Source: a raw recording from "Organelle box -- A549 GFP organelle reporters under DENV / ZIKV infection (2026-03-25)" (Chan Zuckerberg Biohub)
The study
Live A549 human lung adenocarcinoma cells, each well carrying one GFP-tagged organelle marker (NPM1, H2BC21, ACTB, SLC3A2 or G3BP1), were imaged in 3D every 6 h on a spinning-disk confocal. There were two uninfected wells, one Dengue well and one Zika well for this marker.

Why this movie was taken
It is one of 9 NPM1 fields from the Zika well (D1), part of a systematic collection for comparing organelles across conditions; it was not chosen for what it shows. Left: GFP-NPM1, a nucleolus marker, as a maximum projection that may not span the whole cell depth (gamma 0.7; brightest parts can saturate). Right: label-free phase of the same field, one plane. There are only 4 frames, at 0, 6, 12 and 18 h after the first; filming began a few hours after virus was added, exact delay and dose not given. 0.353 µm per pixel. No channel reports which cells are infected. Cells can move, divide or detach unseen between frames. Bleaching, drift and focus are uncorrected. Fields of one well may overlap and are not independent replicates.

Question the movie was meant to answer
Do NPM1 distribution, nuclear shape, or cell number and appearance change over 18 h in a Zika-exposed well, and does any change differ from uninfected or Dengue wells?

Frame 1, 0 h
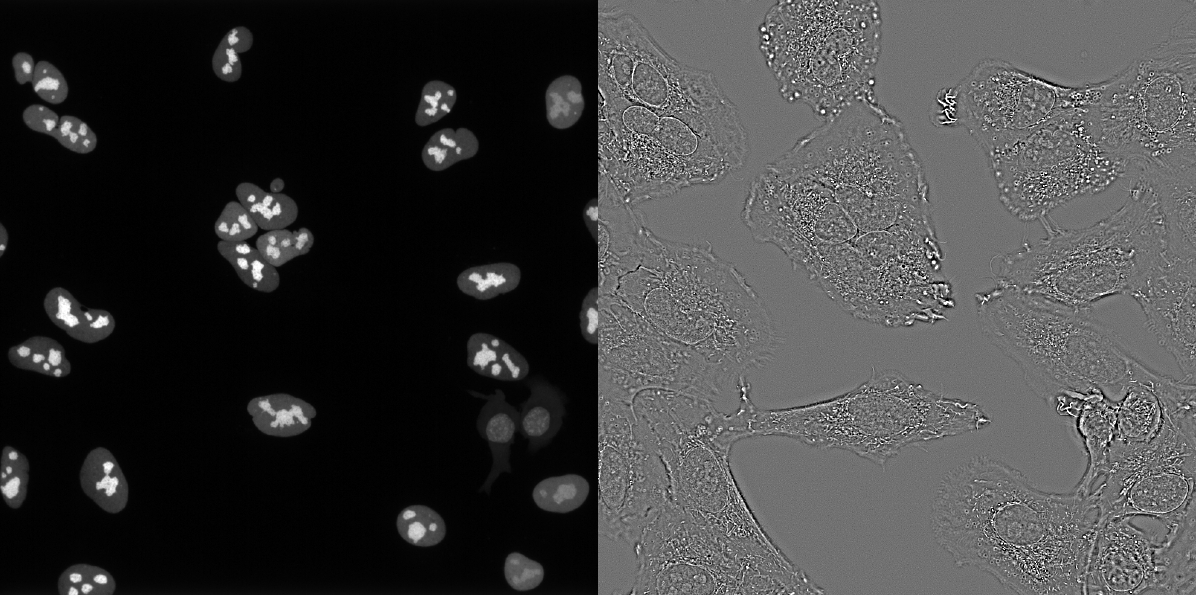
These A549 lung carcinoma cells are building ribosomes, and GFP-NPM1 marks where. NPM1 concentrates in the granular component, the nucleolus's outer layer, where it helps condense and assemble pre-ribosomal particles, while a dilute pool exchanges through the nucleoplasm. When rRNA synthesis fails, NPM1 typically spreads into the nucleoplasm; in mitosis, nucleoli disassemble and it disperses through the cell. Zika replicates on ER membranes in the cytoplasm, but its capsid protein can enter nucleoli, and in infected neural progenitors nucleolar NPM1 falls [PMC5709411], so infection could plausibly disturb this compartment.

Most cells now look to be in interphase with intact nucleoli: NPM1 fills several lobed bodies per nucleus over a fainter nucleoplasm, and the cells lie flat and spread, in islands with open space around them. Two adjacent, compact cells differ, with weak NPM1 in the cytoplasm and small, round, mottled nuclei lacking large nucleoli. They are probably daughters just out of mitosis, re-importing NPM1 and rebuilding nucleoli; uninfected wells contain the same paired form, so it needs no viral cause. Several nuclei are notched or bilobed, and a micronucleus-like body sits beside a tight four-nucleus cluster. Such irregularity is common in this cancer line. A few nuclei have dimmer nucleoli over a nucleoplasm that is not dimmer and often brighter than usual, so their NPM1 seems less strongly held in the nucleolus rather than simply scarcer. Nothing here identifies infected cells, and this is not a pre-infection baseline.

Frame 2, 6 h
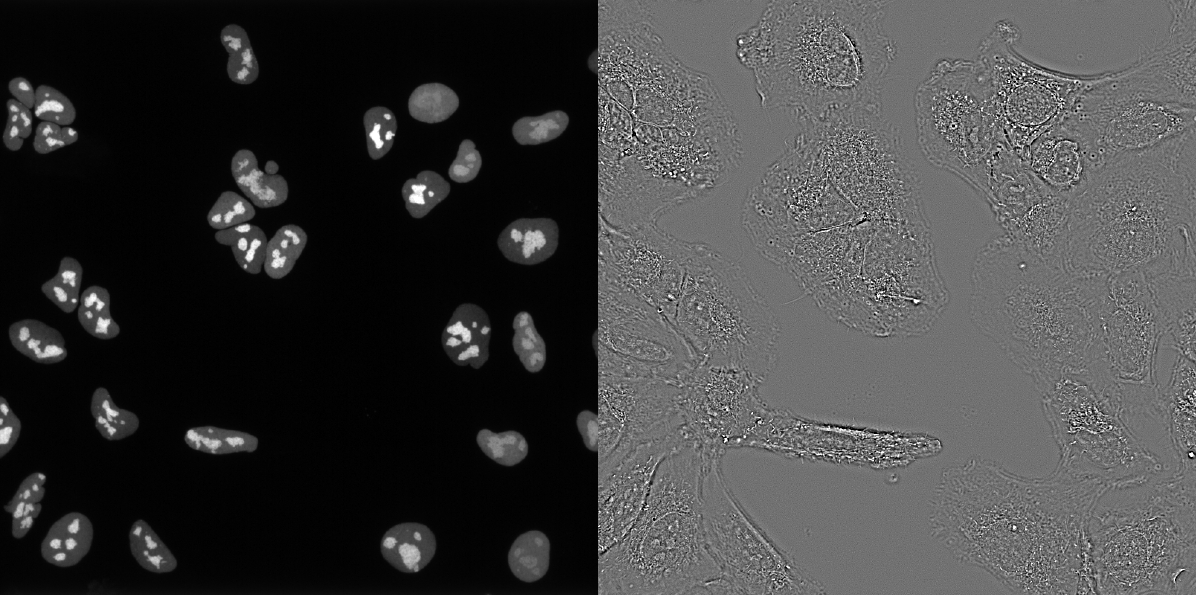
Most cells keep making nucleoli and keep moving, with no sign of widespread nucleolar failure or cell loss: NPM1 still fills bright, lobed bodies in most nuclei. The two compact cells with cytoplasmic NPM1 are gone. Flat cells with dim but clearly lobed nucleoli now lie nearby, which fits daughters that left mitosis, re-imported NPM1 and spread, though the 6 h gap prevents certain tracking.

Three nuclei are loosening their nucleoli. In the four-nucleus cluster, the one beside the persistent micronucleus-like body now has ragged nucleoli that peak about a third below its neighbours'. The bilobed nucleus of the cell above it has frayed too, its nucleoli about a quarter dimmer than at 0 h. Neighbours in the same view keep crisp nucleoli, so focus does not explain this. Among the upper-right cells, a large oval nucleus holds almost uniform NPM1. Approaching mitosis, nucleolar stress or infection could each do this, and some cells hold NPM1 weakly in their nucleoli anyway; nothing here singles out Zika.

The spindle-shaped lower cell has narrowed, and its nucleus is squeezed along the same axis, from about 15 to 9 µm wide, probably by cytoskeletal tension.

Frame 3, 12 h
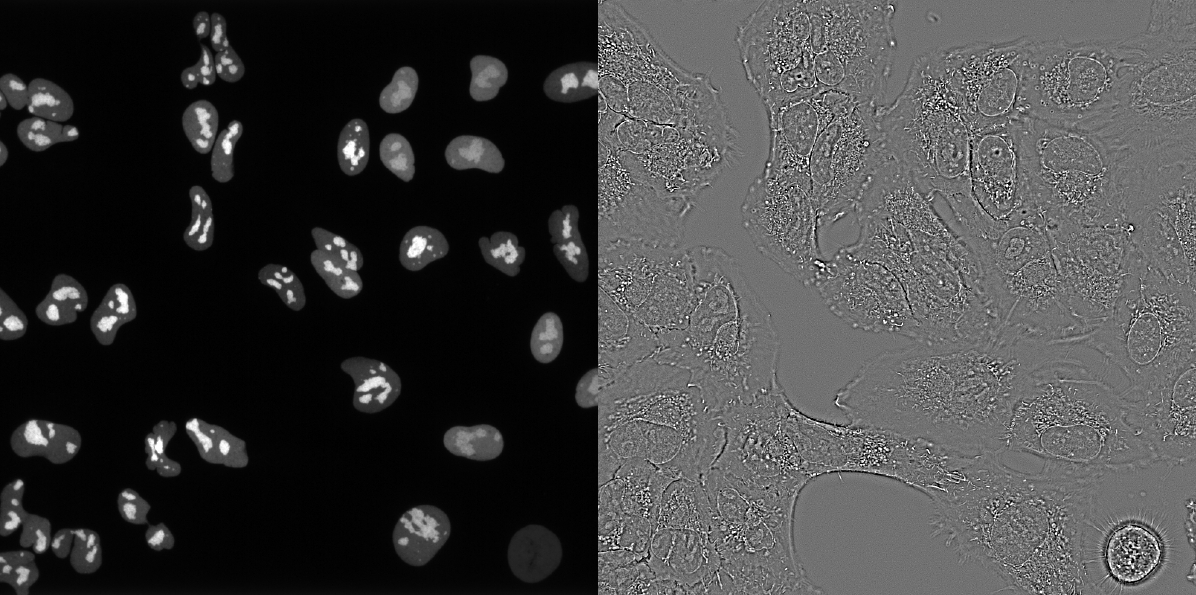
The cells are still dividing, and most keep intact nucleoli. The clearest case is a lower-right cell, flat with dim nucleoli at 6 h, where a rounded cell now sits tethered by fine retraction fibres. NPM1 spreads dimly through its whole body except for a thin central band, probably the excluded metaphase chromosomes. In other work, CDK1 shuts off rRNA synthesis and phosphorylates NPM1, nucleoli come apart, and the nuclear envelope opens.

Each of the three nuclei with loosened nucleoli at 6 h is gone, with two nuclei holding re-formed nucleoli at or beside its place: a dim pair upper right, a deeply lobed pair at the top, and a closely apposed pair above the loosened cluster. The last could partly be migration, but together they favour approaching mitosis over lasting nucleolar stress. The micronucleus-like body can no longer be identified.

At the lower left, one nucleus is pinched into two lobes, each with bright nucleoli, joined by a thin NPM1-containing thread. This may be daughters linked by a chromatin bridge or one strongly constricted nucleus.

More nuclei now occupy the field, through division, migration or both. The spindle cell appears to have spread into a bridge between islands, its nucleus widening as if the squeeze eased. Several nuclei are strongly lobed, as they also are in uninfected wells, so this cannot be assigned to Zika.

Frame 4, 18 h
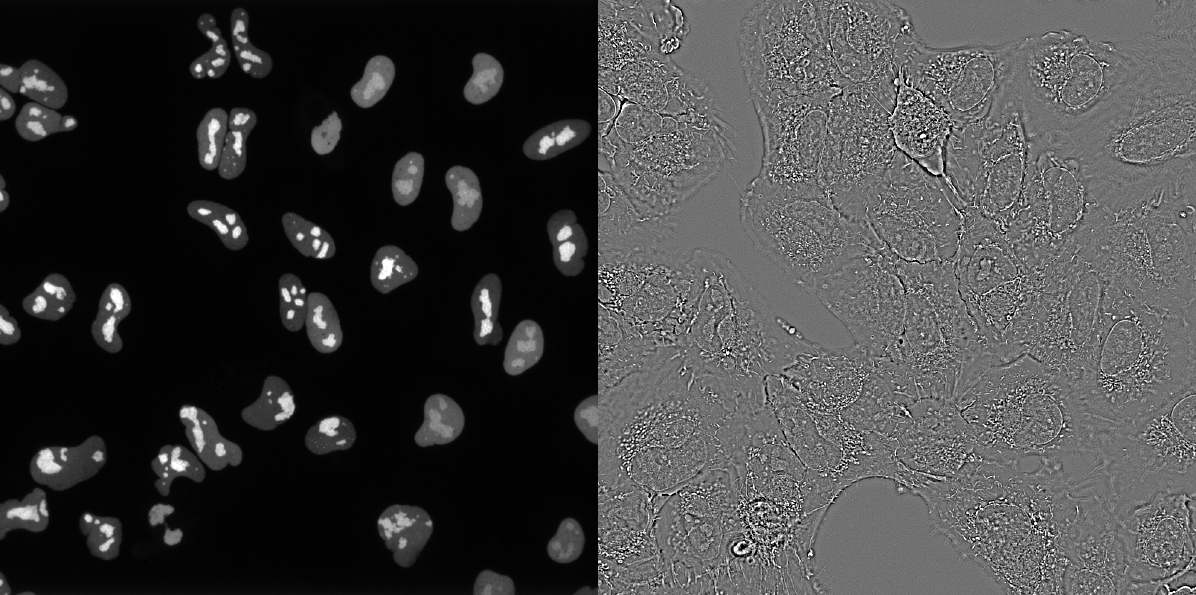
Two cells have lost their nucleoli. At the lower left, the thread-linked nucleus that held bright nucleoli in both lobes at 12 h now holds only diffuse NPM1; the lobes have shrunk by nearly half in area and remain joined by a faint beaded thread. So these lumps were not newly made by fragmentation. Their cell has become dense and granular beside a vacuole-like body that carries faint NPM1, perhaps a bleb. In the upper right, a contracted cell with a thin trailing process holds a small, angular nucleus with the same even NPM1 and a few dark holes; it is probably the nucleus seen there with bright nucleoli at 12 h. In both, NPM1 has left the nucleoli but stays almost wholly in the nucleus. That argues against mitosis or a recent division, where it fills the cytoplasm, and fits severe nucleolar stress or early death. The contracted nucleus is dented beside a faint round cytoplasmic zone. In infected A549 cells, Zika replication vesicles gather on one side of the nucleus [PMC13288479], so infection is possible but untested.

The lower-right mitosis has probably finished: the rounded cell is gone, and dim nuclei with faint nucleoli lie in and near flat cells by its place. The islands also advance, narrowing the cell-free gaps.

Most nuclei still concentrate NPM1 in lobed nucleoli, so any viral effect is not widespread here. Attributing the exceptions to Zika needs an infection marker.

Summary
A549 cells concentrate NPM1 in the granular component of the nucleolus, where pre-ribosomes assemble, while a dilute pool exchanges through the nucleoplasm. Division temporarily dismantles this arrangement. Most nuclei kept bright, lobed nucleoli from 0 to 18 h, so the nucleolar compartment persisted in most cells.

At 0 h, two compact cells with cytoplasmic NPM1 and few formed nucleoli were probably recent daughters; flat cells with nucleoli lay nearby at 6 h. Three nuclei with ragged or almost uniform NPM1 at 6 h were replaced at 12 h by pairs with re-formed nucleoli, probably daughters. The clearest mitosis was the rounded cell with retraction fibres and dispersed NPM1 at 12 h, followed by flat cells with re-formed nucleoli at 18 h. Meanwhile the islands spread and merged, open ground falling from roughly 28% to 10%. Between 12 and 18 h, two cells lost their nucleoli: a thread-linked, two-lobed nucleus and a contracted cell's nucleus both shrank and held only diffuse nuclear NPM1, probably from severe stress or early death. Tracking across 6 h gaps stays uncertain.

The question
Partly. NPM1 distribution did not change broadly. Exceptions at 6 and 12 h mostly fit division; two cells at 18 h look stressed or dying. Visible nuclei rose from roughly 28 to about 40, through division, migration or both. Three uninfected fields and one Dengue field from the same experiment, compared alongside, also gained nuclei (about 1.4 to 1.7-fold), closed their gaps, kept bright nucleoli and contained lobed nuclei, so growth and lobing here show no Zika-specific change. No nucleus collapsed with diffuse NPM1 was seen in those uninfected fields; the Dengue field held several rounded, granular cells with dim, disordered NPM1 at 18 h. Two cells in one Zika field are too few to call a difference. Infection state is unknown, infection may be sparse or early, and there is no pre-infection baseline.

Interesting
1. Cells with dim nucleoli group together on the right throughout, and probable daughters stay dim. Their nucleoplasm is about 1.5 times brighter than usual at 12 h and mean nuclear NPM1 nearly normal, so NPM1 is partitioned differently rather than simply scarce. Similar cells occur in uninfected wells. A clone may carry a fusion that binds nucleoli weakly, or more competing untagged NPM1. Moderately confident about the pattern, low about cause. Test by sequencing the tagged allele, photobleaching recovery and total-NPM1 staining.

2. Near the top, one large cell at 6 h is replaced at 12 h by two neighbours with deeply lobed nuclei. At 18 h the thin neck in one has thickened, but both remain elongated or lobed. Lobing may follow nuclear reassembly after mitosis and only partly relax, or reflect crowding. Low to moderate confidence. Test with 10-minute imaging of chromatin and lamin, in uninfected cells too.

3. At 18 h both collapsed nuclei hold diffuse NPM1 at almost the same level, and one is dented by a round cytoplasmic zone. Shared nucleolar failure before death, perhaps in infected cells with a perinuclear replication cluster, would explain this; uninfected death could too. Low confidence about cause. Test by staining fibrillarin, nascent rRNA, cleaved caspase-3, double-stranded RNA and Zika antigen, comparing infected cells with uninfected neighbours.

